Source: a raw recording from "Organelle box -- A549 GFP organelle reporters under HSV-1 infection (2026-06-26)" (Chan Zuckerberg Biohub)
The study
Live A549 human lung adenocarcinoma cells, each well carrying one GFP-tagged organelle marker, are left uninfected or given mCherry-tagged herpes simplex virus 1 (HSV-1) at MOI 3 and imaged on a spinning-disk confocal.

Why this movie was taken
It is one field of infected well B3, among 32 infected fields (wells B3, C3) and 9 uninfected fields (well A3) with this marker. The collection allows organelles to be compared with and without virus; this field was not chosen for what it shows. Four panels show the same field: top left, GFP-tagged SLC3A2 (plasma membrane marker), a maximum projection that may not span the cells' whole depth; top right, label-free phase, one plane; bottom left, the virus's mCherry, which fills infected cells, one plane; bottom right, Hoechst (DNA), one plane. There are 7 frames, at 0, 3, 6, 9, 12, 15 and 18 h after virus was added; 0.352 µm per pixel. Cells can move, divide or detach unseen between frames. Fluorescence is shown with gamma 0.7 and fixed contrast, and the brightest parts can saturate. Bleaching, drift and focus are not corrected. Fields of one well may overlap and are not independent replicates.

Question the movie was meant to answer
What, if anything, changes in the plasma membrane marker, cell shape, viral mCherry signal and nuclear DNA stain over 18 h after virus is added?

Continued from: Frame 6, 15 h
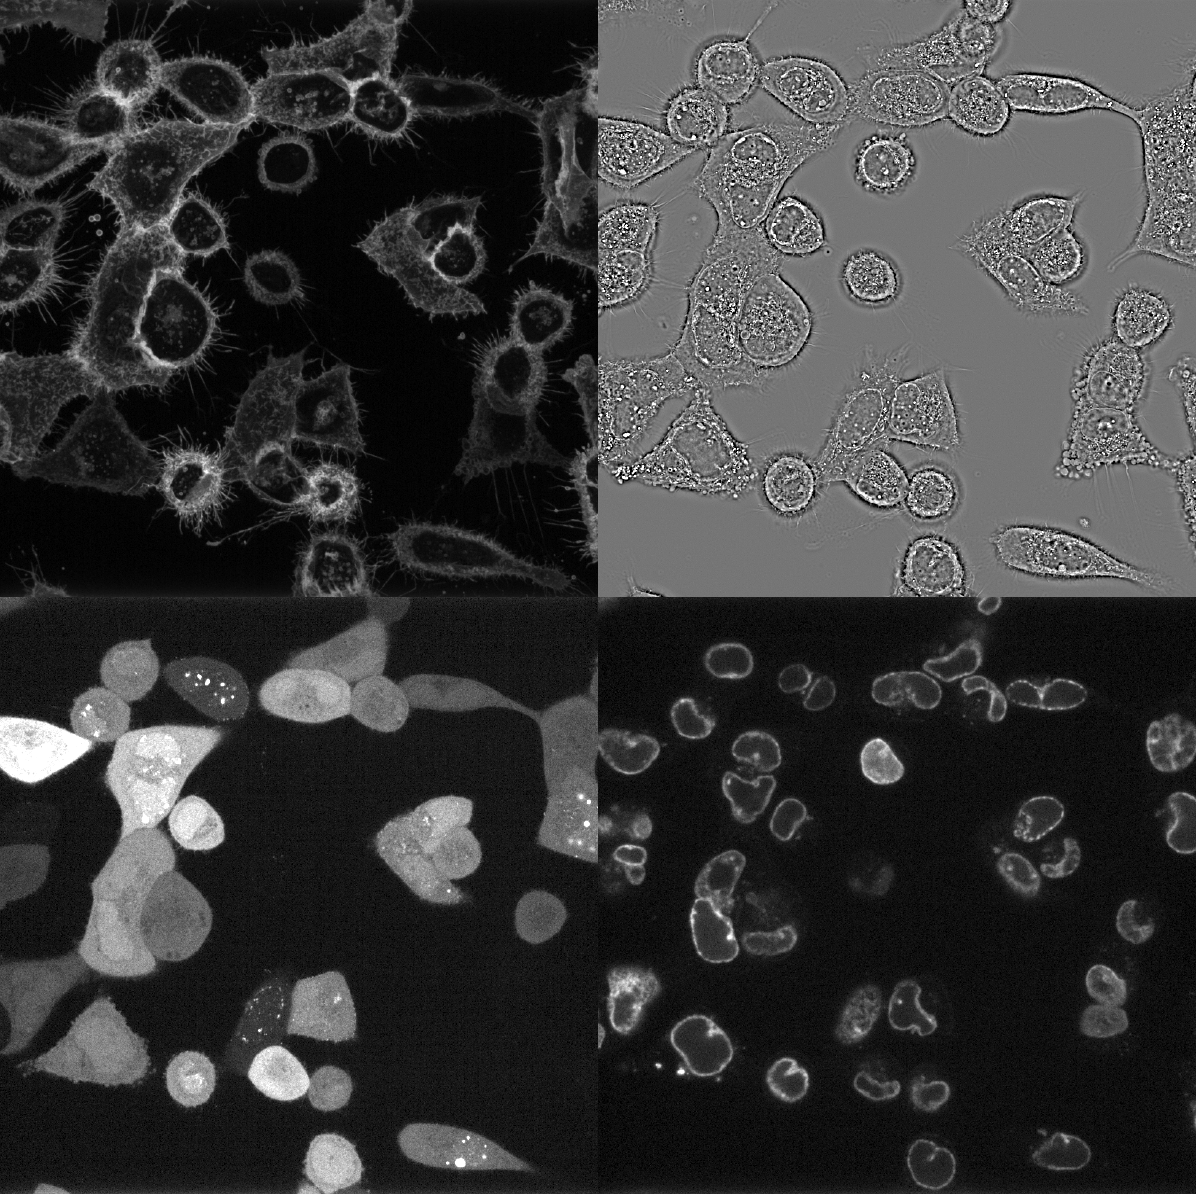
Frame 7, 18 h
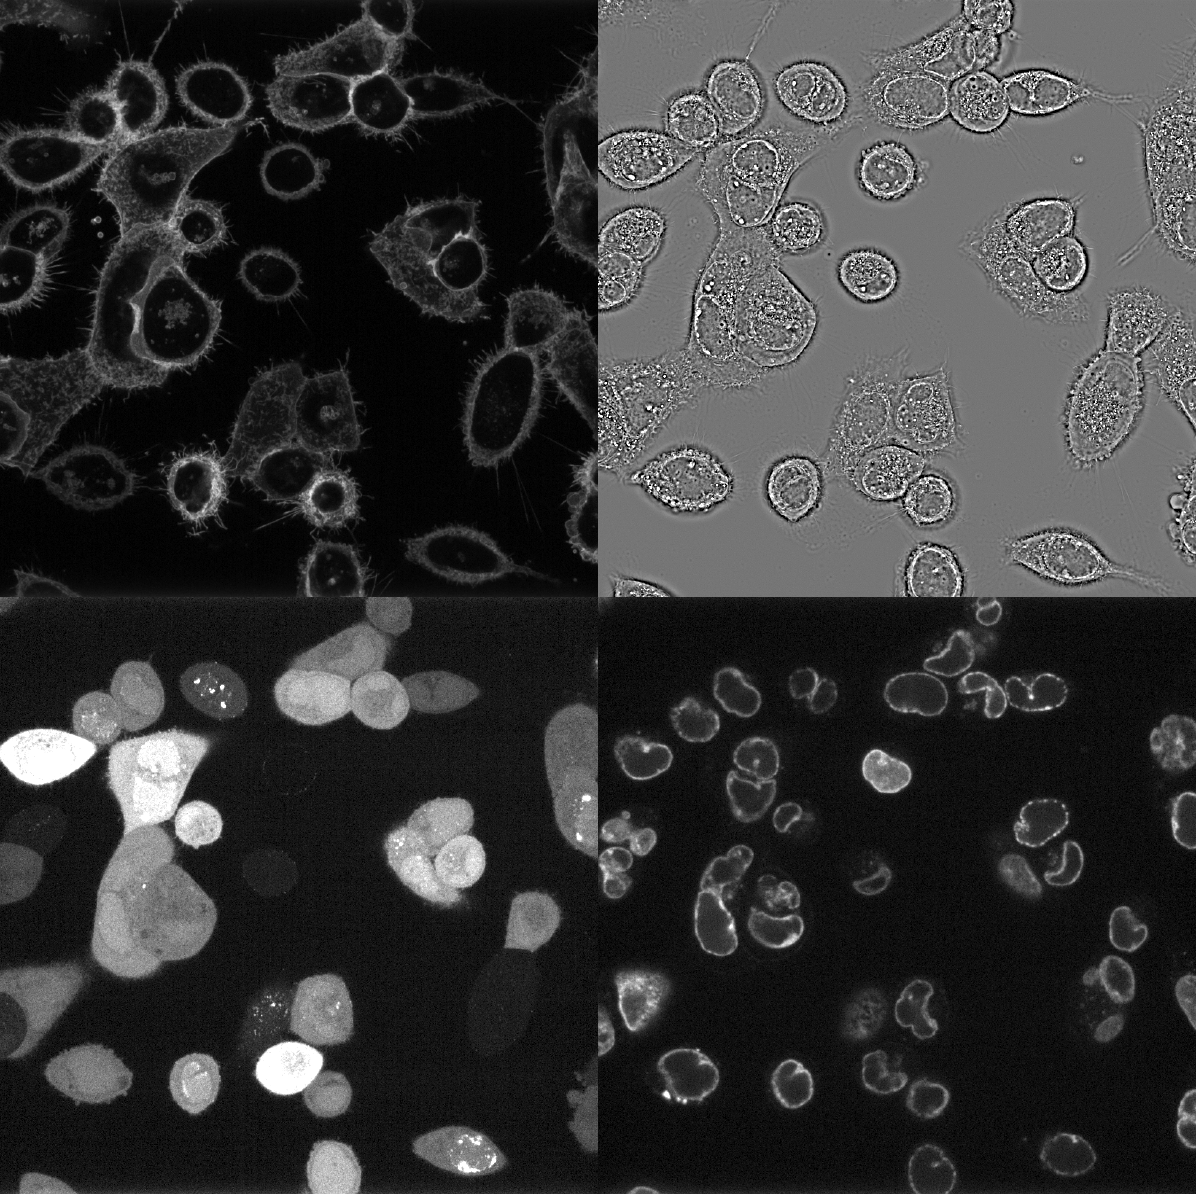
Infected cells are approaching a plateau of viral product: mCherry across the field hardly rises, although individual cells differ. The flat and round members of the right-hand trio brighten strongly and the bright lower-cluster cell reaches saturation, while others hold or dim slightly. Faint signal in a central round cell and a large oval right-hand cell suggests late or weak expression, while another round cell with bright DNA stays dark. That large oval now holds two nuclei inside one outline, where a round cell and a blebbing flat cell overlapped at 15 h. No SLC3A2 border separates them, so fusion is possible, but overlap or engulfment is not excluded.

mCherry is enriched over the crescent nucleus of the domed cell, supporting reporter entry into DNA-poor nuclear space. In a top-chain cell, a lobed nucleus becomes a broad oval with thin-rimmed DNA, consistent with expanding replication compartments.

The triangular cell contracts to an oval with fewer blebs and the lower spindle cell shortens, whereas a round positive cell on the right respreads. SLC3A2 still encloses cells, with smoother outlines and shorter spikes, but averages only about half its 0 h level per area of cell, even in cells that were round throughout. Host shutoff, internalisation or projection depth could contribute.

Clumped DNA is again distinct beside the domed cell's nucleus, probably the same engulfed corpse, so it has not been fully digested.

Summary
HSV-1 converts these A549 cells into sites of viral gene expression while their plasma membrane persists but loses SLC3A2 signal. At 0 h, SLC3A2 outlines a mostly flat, connected island without detectable mCherry. By 3 h many cells have contracted and lost contacts, before any reporter is seen. Three uninfected fields instead spread from about 60–64% to 93–100% cover over 18 h, so handling alone is an unlikely cause. mCherry appears in about nine cells at 6 h, about twenty-five at 9 h (sixteen clearly) and about thirty at 12 h. After that, accumulation in existing positives dominates, and the field nears a plateau at 15–18 h. Staggered first-round infection and spread from neighbours both fit this rise.

From 6 h, DNA increasingly lies in rims and crescents, and at 15–18 h mCherry overlies some DNA-poor nuclear interiors. From other work, HSV-1 replication compartments expand and push host chromatin outward [PMC6832731]; here they are inferred, not labelled. Shape stays dynamic: some positive cells respread and rejoin neighbours by 12–15 h, while the triangular cell blebs at 15 h and becomes oval by 18 h.

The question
The movie largely answers this when set beside uninfected fields. mCherry clearly rises from undetectable (0–3 h) to strong in most cells (15–18 h), unevenly between cells; uninfected fields stay at background. Nuclei with a centre dimmer than their rim rise from none at 0 h to about a quarter at 6 h and 70% at 18 h, against 0–3% in uninfected fields, although focus changed and rounding can deform nuclei. Cover falls from 76% to 53% by 6 h and 38% by 18 h, and some cells later respread. Nuclei stay at about forty, whereas they increase in uninfected fields, where mitotic figures appear.

SLC3A2 moves from shared borders to spiky outlines and retraction fibres, then smoother outlines. Its mean signal per area of cell falls by about half over 18 h, as it does in two other infected fields; uninfected fields range from a quarter lower to a third higher. The fall continues at steady cover (9–15 h) and in cells already round, so shape and bleaching explain it poorly. Projection depth and focus still limit its exact size, and internalisation, degradation or lost synthesis cannot be told apart; HSV-1 does destroy host mRNA broadly [PMC7925104]. Infected and uninfected fields come from different wells, with only one uninfected well.

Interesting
1. Contraction and, in some cells, rim-weighted DNA precede clear mCherry. A top-group cell has a crescent nucleus at 3 h with mCherry at background, is barely above it at 6 h and is clearly positive at 9 h. Early infection probably alters cells before the reporter accumulates; confidence is moderate for contraction and low for the nucleus. UV-inactivated virus and ICP4/ICP8 staining would test this.

2. A lower-cluster cell holds bright mCherry puncta but a low diffuse signal that does not rise from 12 to 18 h, and its nucleus stays textured at 15–18 h. It may restrict infection, with reporter or autofluorescent material in lysosomes. The pattern is clear; the cause is uncertain. LAMP1 labelling, a no-mCherry virus and viral DNA staining would help.

3. Fragmented DNA present at 0 h lies within a membrane ring inside another cell at 6 h. Clumped DNA beside the domed cell's nucleus at 18 h is probably the same corpse. Engulfment is likely; digestion and any delay in the host's infection are speculative. Frequent z-stacks with phagosome and acidity markers, comparing engulfing and other cells, would test both.

